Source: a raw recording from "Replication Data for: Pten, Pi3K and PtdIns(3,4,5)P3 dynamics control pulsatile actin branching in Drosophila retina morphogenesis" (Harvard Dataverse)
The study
The authors film living Drosophila retinas (pupal, inferred; exact age not recorded) by confocal microscopy, comparing wild-type eyes with eyes altered for Pten, Pi3K or Rac, using reporters of junctions, F-actin, myosin II, Abi, PIP3 and related proteins. General knowledge: Pi3K makes the lipid PIP3 and Pten removes it; each ommatidium shows four cone cells inside two primary pigment cells, surrounded by lattice cells and bristles.

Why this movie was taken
It is one of several recordings of this reporter in pten3 mutant eyes (EGUF method), collected with wild-type and Pi3K21B mutant eyes for comparison. Grey is ubi-GFP::Abi, a subunit of the WAVE regulatory complex. Single panel, face-on view, 0.113 µm per pixel in the source, downscaled here; 60 frames, interval not recorded but inferred to be 1 min. No stimulus is recorded. Stacks were z-aligned, smoothed, projected and drift-corrected; black margins are padding. The eye is curved and the slab thin, so dark areas, fading or changes in visible area can reflect focus drift or bleaching. Brightness is not comparable between movies.

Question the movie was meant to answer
Where is Abi found in the cells of a pten3 mutant retina, and does its level or distribution, or the shape of the cells, change over the recording?

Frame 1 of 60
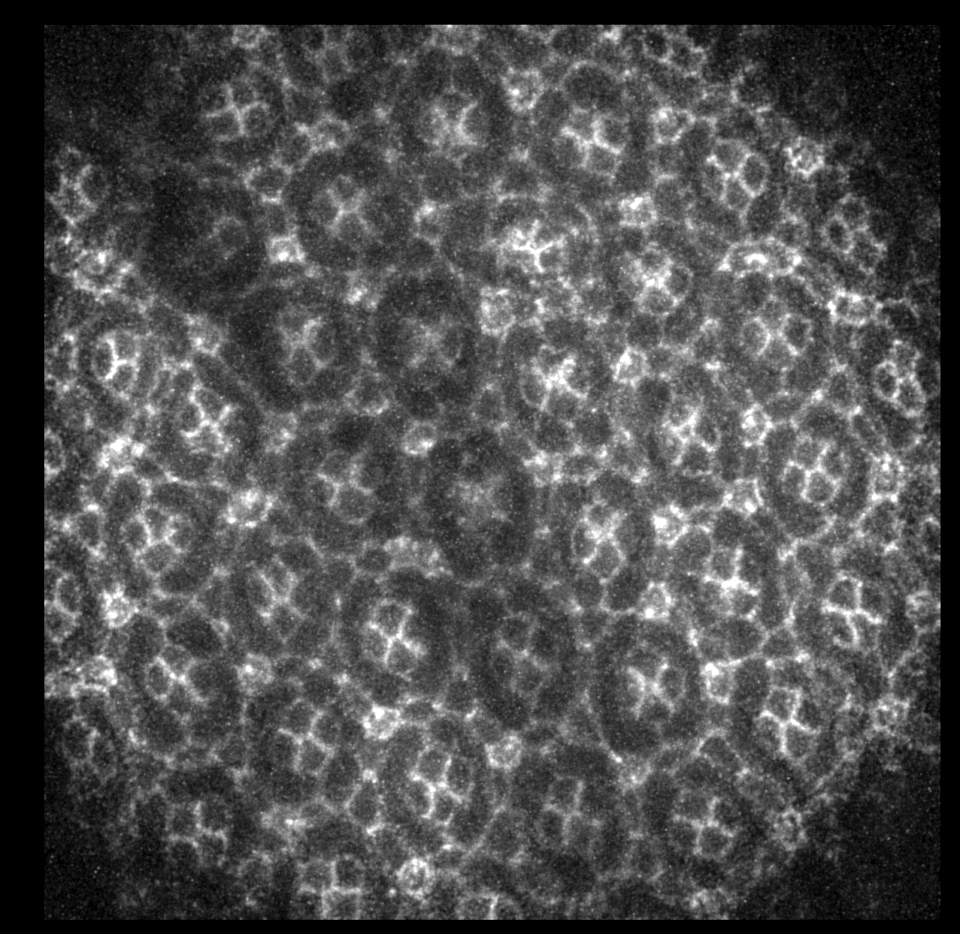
This is a pupal retinal epithelium seen at its apical face, where four lens-secreting cone cells sit inside two primary pigment cells, and lattice cells and bristle groups fill the spaces between ommatidia. Abi belongs to the WAVE complex, which Rac activates to drive Arp2/3-branched actin; in other epithelia this protrusive actin pushes on contacts and counters myosin II shortening. PIP3 helps recruit and activate WAVE, so losing Pten, which removes PIP3, should probably raise or spread WAVE activity. The movie asks where Abi sits under that condition and whether contacts then change.

At the start, the cone cells hold Abi most strongly at the contacts they share, tracing a cross or H in most ommatidia, and the bristle groups are comparably rich. Lattice cells carry weaker, uneven outlines, and primary pigment cells have low signal through their broad apices. Because the ubi promoter drives the reporter in all cells, these differences probably reflect mainly localisation and membrane packing. The lattice is not yet a tidy single row: rounded cells cluster between ommatidia, and cone quartets vary in shape, consistent with unfinished or disturbed packing. One frame cannot separate those, nor attribute them to pten loss; the dim central ommatidia may lie slightly out of the imaged plane.

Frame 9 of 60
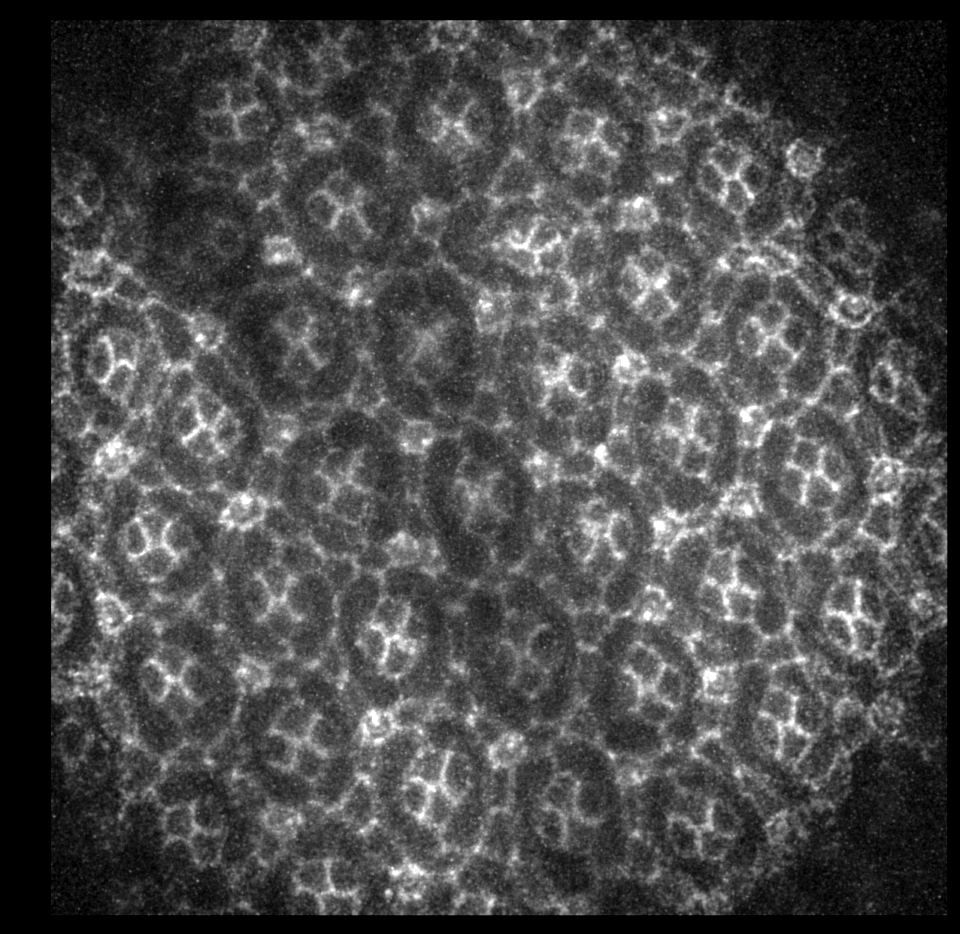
The retina keeps its cellular arrangement over these roughly eight minutes, while Abi continues to redistribute within contacts that persist. Cone cells still concentrate it where they meet one another, but single arms of the cross or H brighten and dim from frame to frame without a lasting trend. This fits local WAVE turnover at stable junctions, though small focal shifts could contribute. The quartets I can follow do not clearly exchange neighbours.

Lattice cells show similarly patchy, flickering outlines. In other work on this eye, lattice contacts alternately shorten under myosin II and expand under branched actin; here I cannot follow a full cycle on any one contact. Near the edge of the eye, lattice cells between two bristle groups resolve into paired, nearly parallel borders from about frame 5, and the adjoining bristle group looks more ring-like. Because an ommatidium beside them fades meanwhile, a shift in the imaged plane explains this better than new packing. Nothing yet indicates a tissue-wide rise or loss of Abi.

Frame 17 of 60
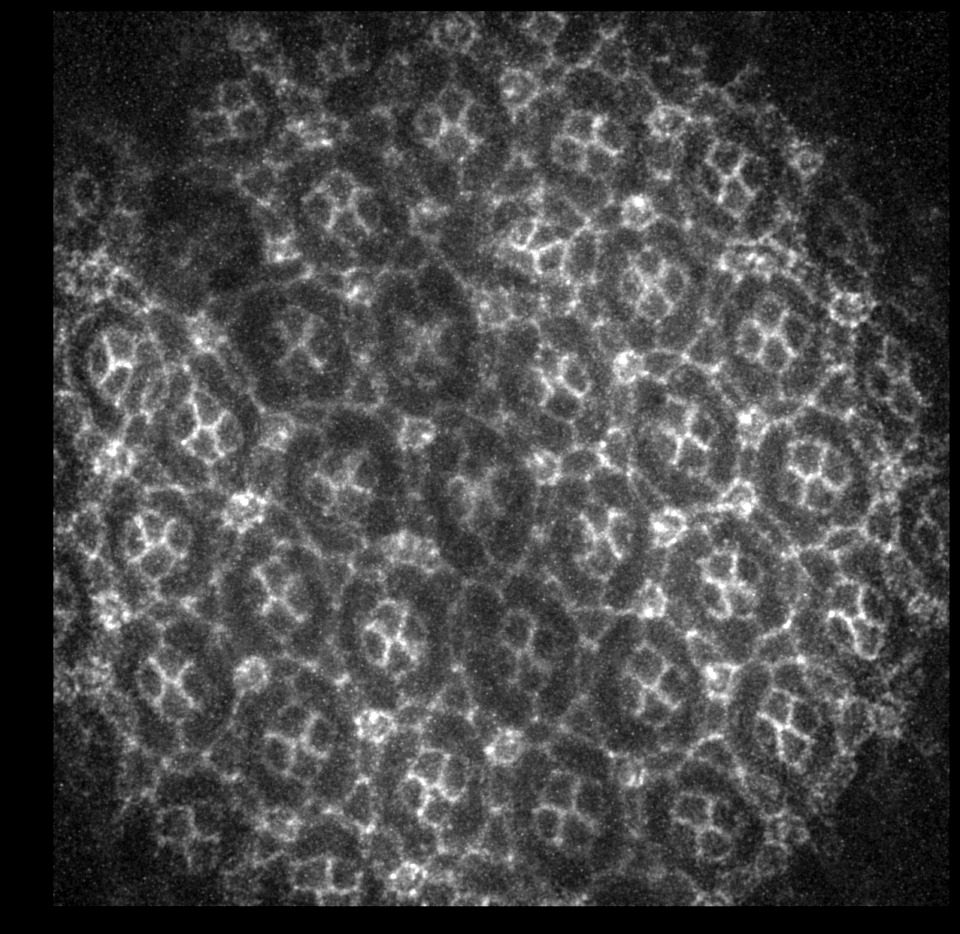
Abi keeps its pattern through this interval, strongest at cone-cell contacts and bristle groups, while more lattice borders now show it as continuous lines. Two bristle groups beside an ommatidium toward the eye's edge stay joined by a lattice link that was already there at the start. Its Abi becomes a little more continuous around frame 15, but at frame 17 it is no stronger than at frame 9, and in several frames it splits into two borders, as expected if a narrow lattice cell spans the gap. Smooth outer edges of primary pigment cells also emerge around their neighbours. Cone outlines sharpen across the field at the same time, while ommatidia and a bristle group at the margins blur or fade, so the imaged plane probably now cuts the curved epithelium nearer its junctions. That would also mean some of the rounded lattice profiles I took as loose packing reflected section depth.

Cone cells still vary which shared arm carries most Abi. In the quartet beside those bristle groups, a short central contact is clearer than before, but without a sustained shortening and regrowth I cannot call it neighbour exchange. The interval supports flickering Abi within persistent contacts, not a tissue-wide change.

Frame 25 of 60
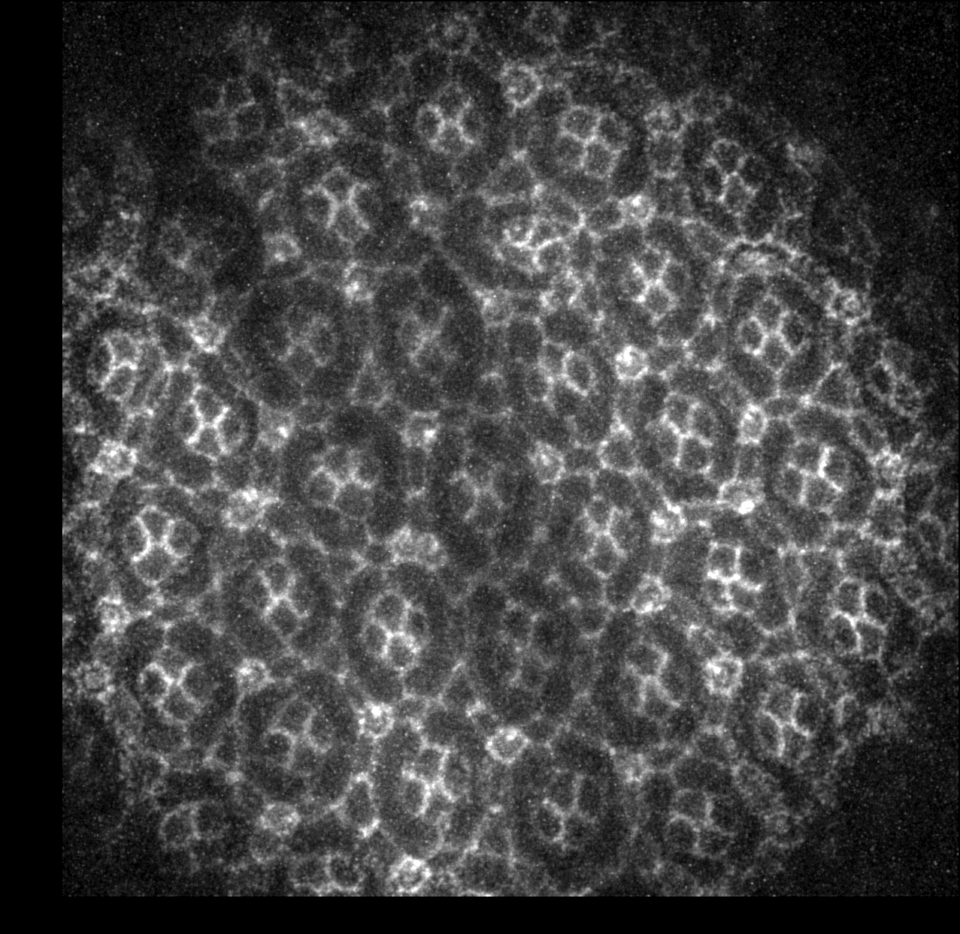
Lattice and cone cells keep their neighbours while Abi shifts along the contacts between them. The lattice link between the two bristle groups persists throughout, but its Abi rises to one strong, continuous line at frame 23, about a fifth above its frame-17 level, then drops back within a minute; by frame 25 the brightest spot sits at the edge of the outer bristle group. A second lattice contact, leading toward the eye's edge, strengthens and weakens more than once while nearby cone contacts stay resolved. That makes local WAVE recruitment and release over a minute or two plausible, although a thin section could still miss a contact briefly. I cannot tie either change to a measured lengthening or shortening.

In the quartet beside the joined bristle groups, the pattern of shared cone contacts looks different by the end, but the intermediate shapes do not show one junction collapsing and a new one growing. Signal falls slightly everywhere, by about 7% near the margin and 3% at the centre. Bleaching together with slow focus drift over the curved eye would produce that gradient, so it is not evidence that the cells are losing Abi.

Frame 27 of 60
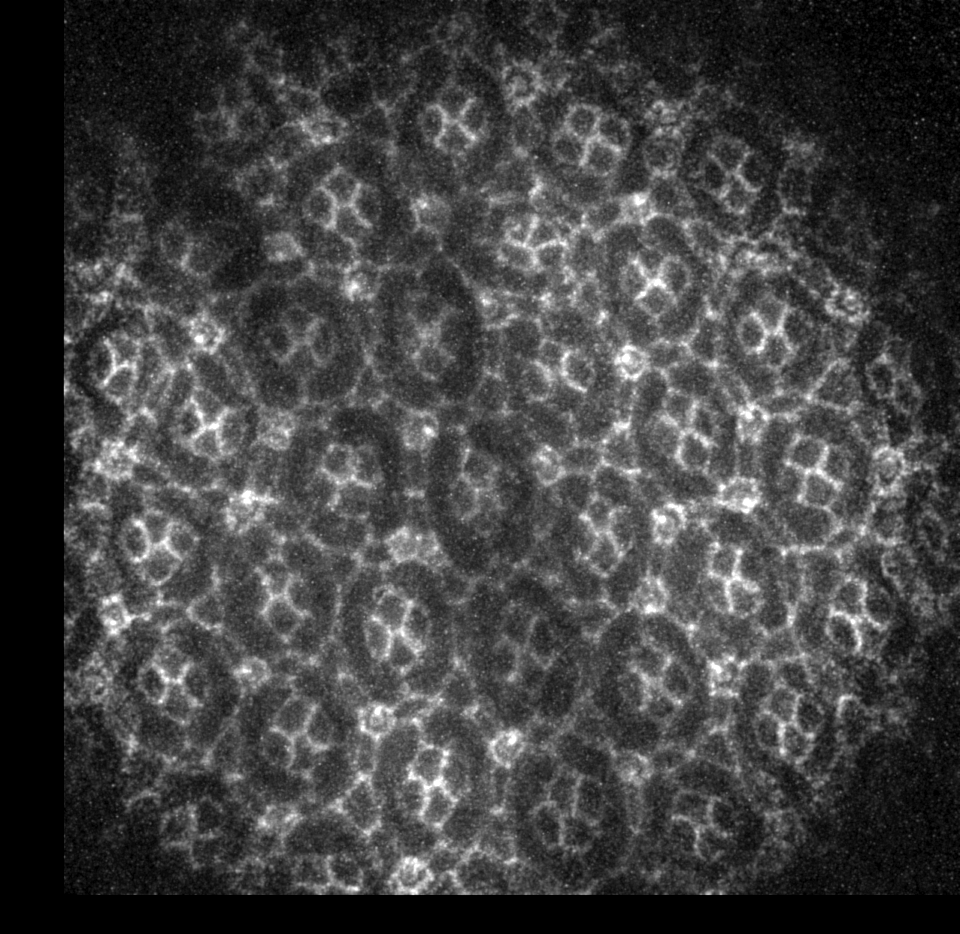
Abi varies within existing contacts over these roughly two minutes, and the cells keep their neighbours. The lattice link joining the two bristle groups, which has held Abi since the start, dims slightly and is thin and patchy at frame 27. The outer of those bristle groups keeps a narrow, flattened apex with a bright spot on one side that weakens a little. A lattice contact one ommatidium nearer the eye's edge goes the other way: beaded at frame 25, it is continuous again at frames 26 and 27, back to the level it held a few minutes earlier. Both changes are small and no larger than the usual minute-to-minute swings, so local WAVE release and recruitment is possible but not demonstrated; noise or a tilt in the section could do the same.

In the quartet beside that bristle group, Abi goes from one dominant cone-cell arm to a more even distribution across the shared contacts, without a visible junction collapse. Two dim central quartets also become better outlined, which suggests the section depth changed again. These short shifts cannot be assigned to pten loss without the wild-type movie.

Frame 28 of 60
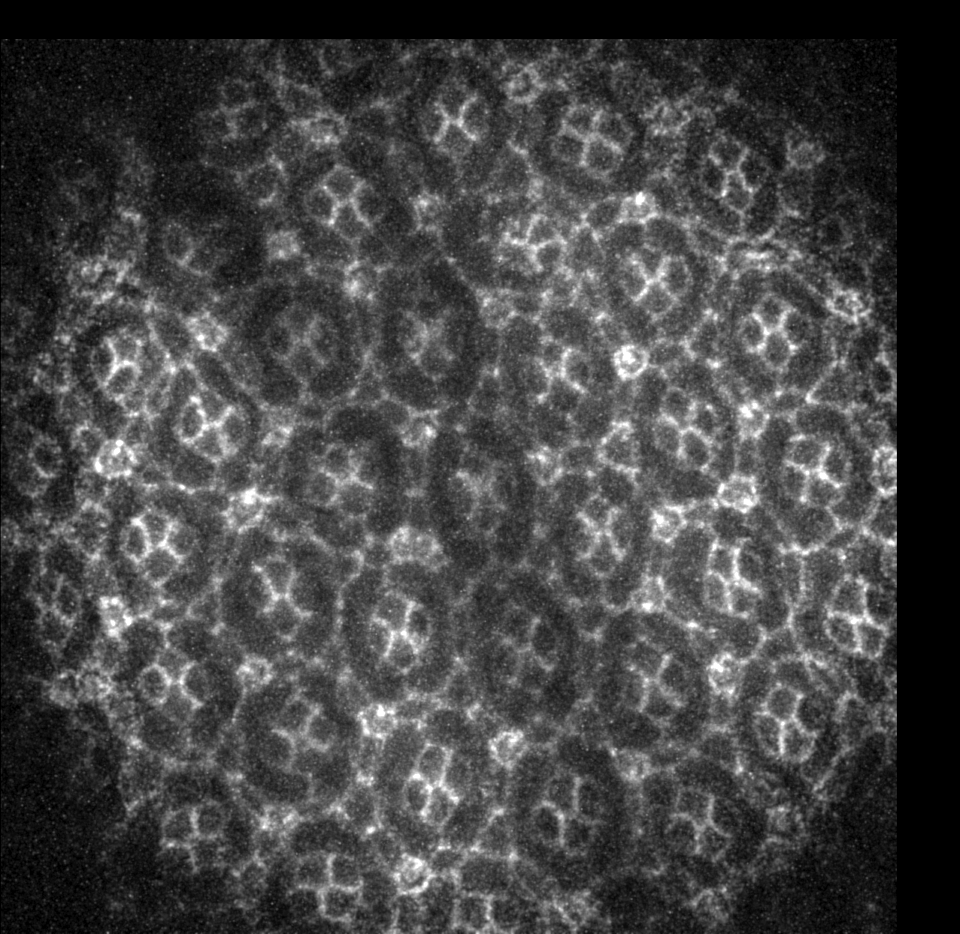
The retinal cells keep their arrangement, and Abi remains richest at cone-cell contacts and bristle groups. The imaged field jumps abruptly here, adding ommatidia along one side and trimming the other, while ommatidia visible in both frames keep their relative positions. This is the eye being recentred or moving as a whole, not cell flow, and the true gap may exceed a minute.

Focus changed in the same step: the margin of the eye gains about 5% in signal while the centre gains less than 1%, as if the slab were moved back down over the curved surface. A central quartet loses its outlines, while near the trimmed side a quartet gains a complete set of shared contacts and paired lattice borders sharpen. The lattice link joining the two bristle groups is slightly more continuous, and the outer bristle group, narrow a frame ago, shows a rounder ring. Because these arrive with the refocus, neither can be credited to WAVE recruitment or to relaxing bristle cells. Cone contacts beside them also differ in Abi, but no neighbour exchange is resolved.

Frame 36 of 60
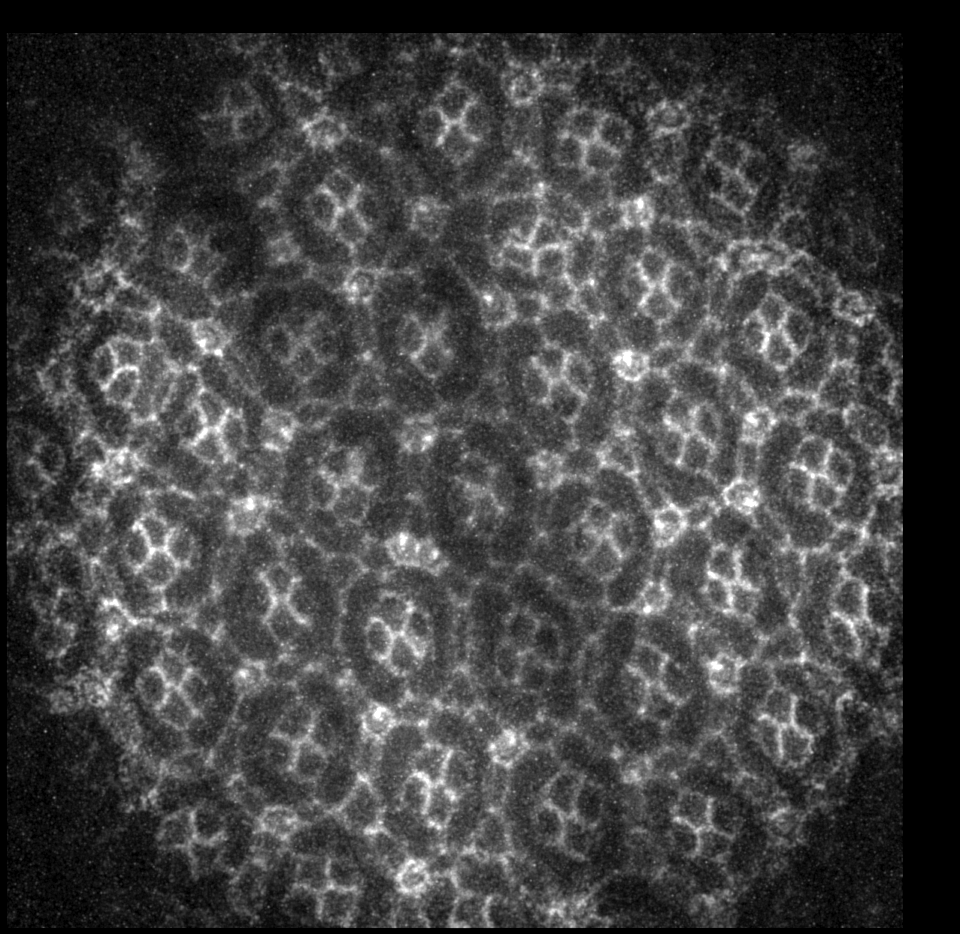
The retina holds its arrangement over these roughly eight minutes, with Abi still richest at cone-cell contacts and bristle groups and low across primary pigment cells. The link between the two bristle groups varies in strength but is present throughout, so that border persists even when its Abi becomes patchy. One of those groups and the next one toward the eye's edge are joined by paired lattice borders, which are clearest from about frame 31. This suggests a narrow lattice cell spanning them, seen better rather than newly formed.

In the quartet beside the joined bristle groups, Abi shifts among cone contacts and the central contact looks different from frame to frame, but no lasting new neighbour pairing emerges. WAVE turnover may contribute. Two central quartets are more completely outlined by frame 36. At one margin, a cone group that was a dim, partial outline becomes clearer frame by frame, while ommatidia on the opposite margin fade. Cells would not build junctions on one side as they lose them on the other, so the eye is probably tilting slowly under the slab. The slight fall in overall signal fits that and bleaching, and no progressive cell-shape change is seen.

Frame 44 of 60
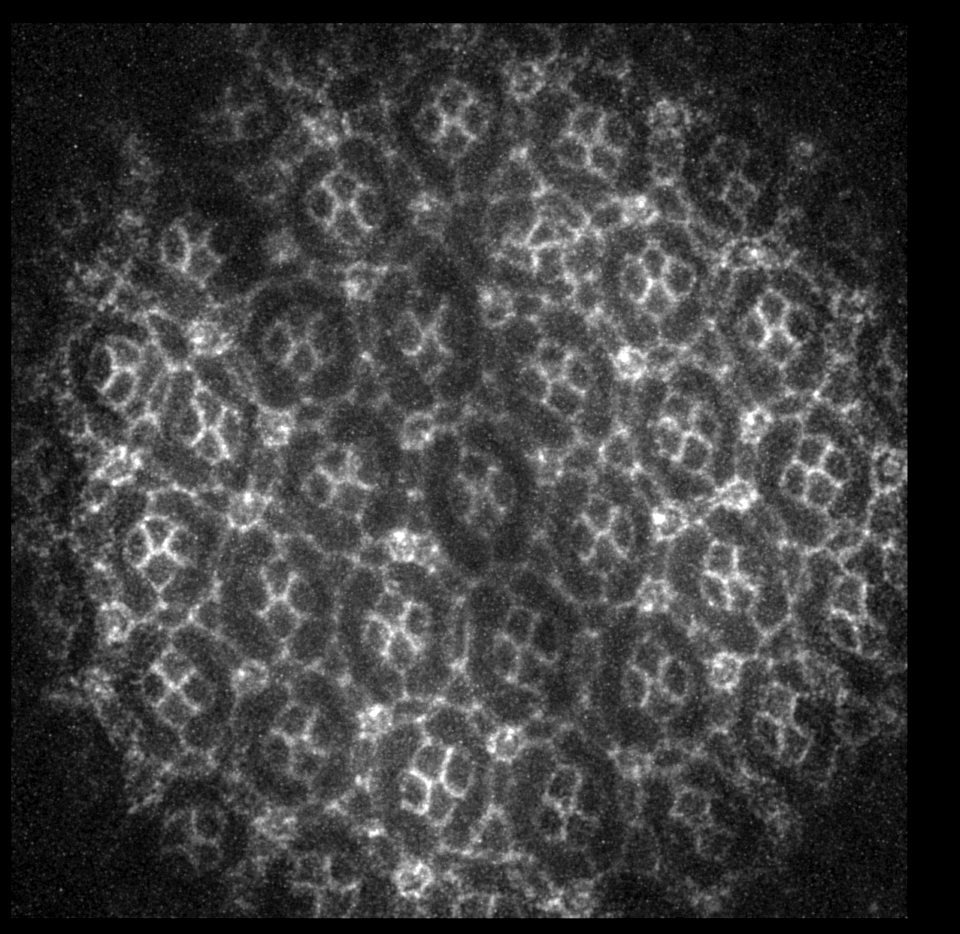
The retina keeps its cell neighbours while Abi continues to shift within existing contacts. The clearest local change is at the bristle-to-bristle link: its outer bristle group is flattened around frames 38 to 40, shows an open, rounder ring at frames 41 and 43, and at frame 44 merges with the link, which is then a strong, nearly continuous line. The flattening therefore lasts only a few minutes, too short and reversible to count as lasting apical constriction. A different section through a tapered cell group would look the same. The paired lattice borders leading outward from that group have meanwhile become harder to see.

Beside the adjacent ommatidium, lattice borders meeting at a Y-shaped vertex are clear again from about frame 39; they had been resolved in earlier minutes too, so these contacts are old ones. Several marginal quartets dim or lose outlines as some inner ones sharpen, and the lit area of the eye shrinks, which fits the slab drifting upward off the curved margin. One marginal cone group goes against this and keeps growing clearer, as expected if the eye is also tilting. The distorted marginal cone profiles are therefore poor evidence of shape change or neighbour exchange.

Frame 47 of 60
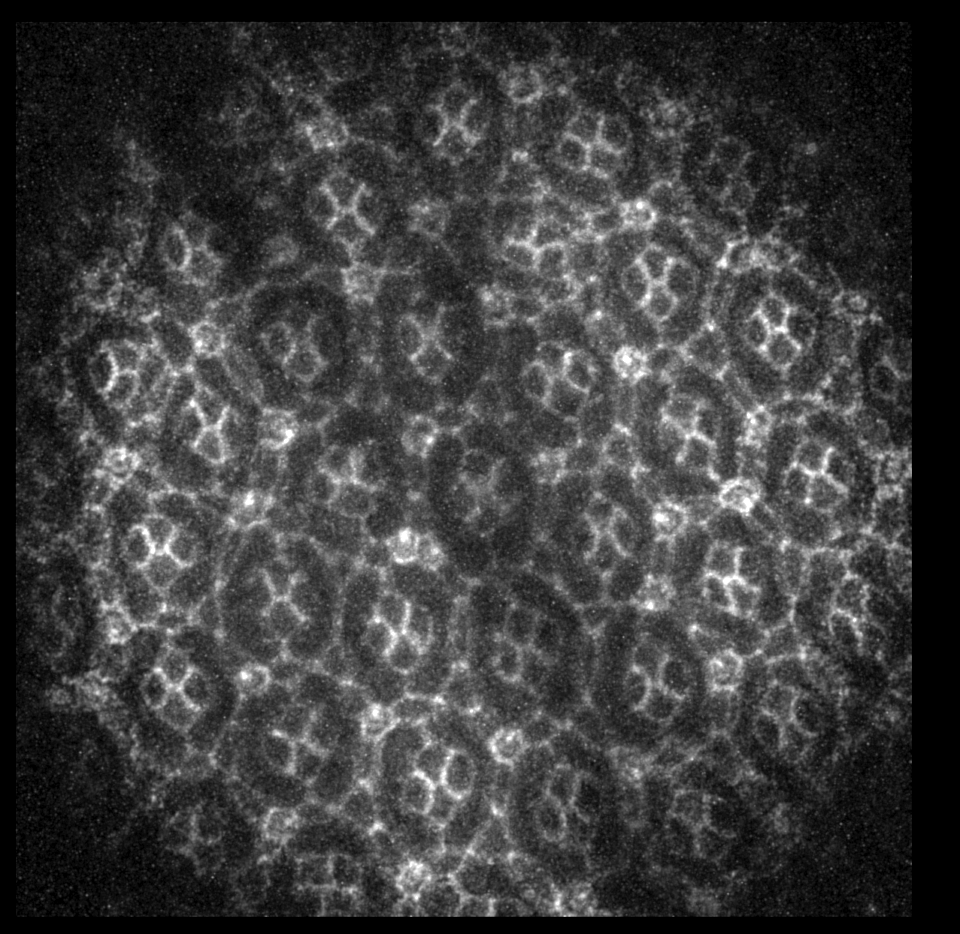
The bristle group at the outer end of the bristle-to-bristle link shows an open, ring-like apex again over these three or so minutes, while Abi on the lattice contact joining the two groups falls from a strong line to a thin, patchy one. WAVE release as the bristle cells relax could produce this pairing. However, the paired lattice borders leading outward are also easier to see again, so a change in section depth is at least as likely. The lit area of the eye has also shrunk to its smallest so far, with the margin dimming more than the centre, so the slab is still drifting. A quartet at one margin nevertheless keeps coming into view, which again points to a slow tilt of the eye.

In the adjoining ommatidium, cone-cell Abi shifts toward one long, bent line of contacts by frame 47, without a resolved neighbour exchange. The lattice borders at the Y-shaped vertex persist, so the contacts outlast these swings in Abi.

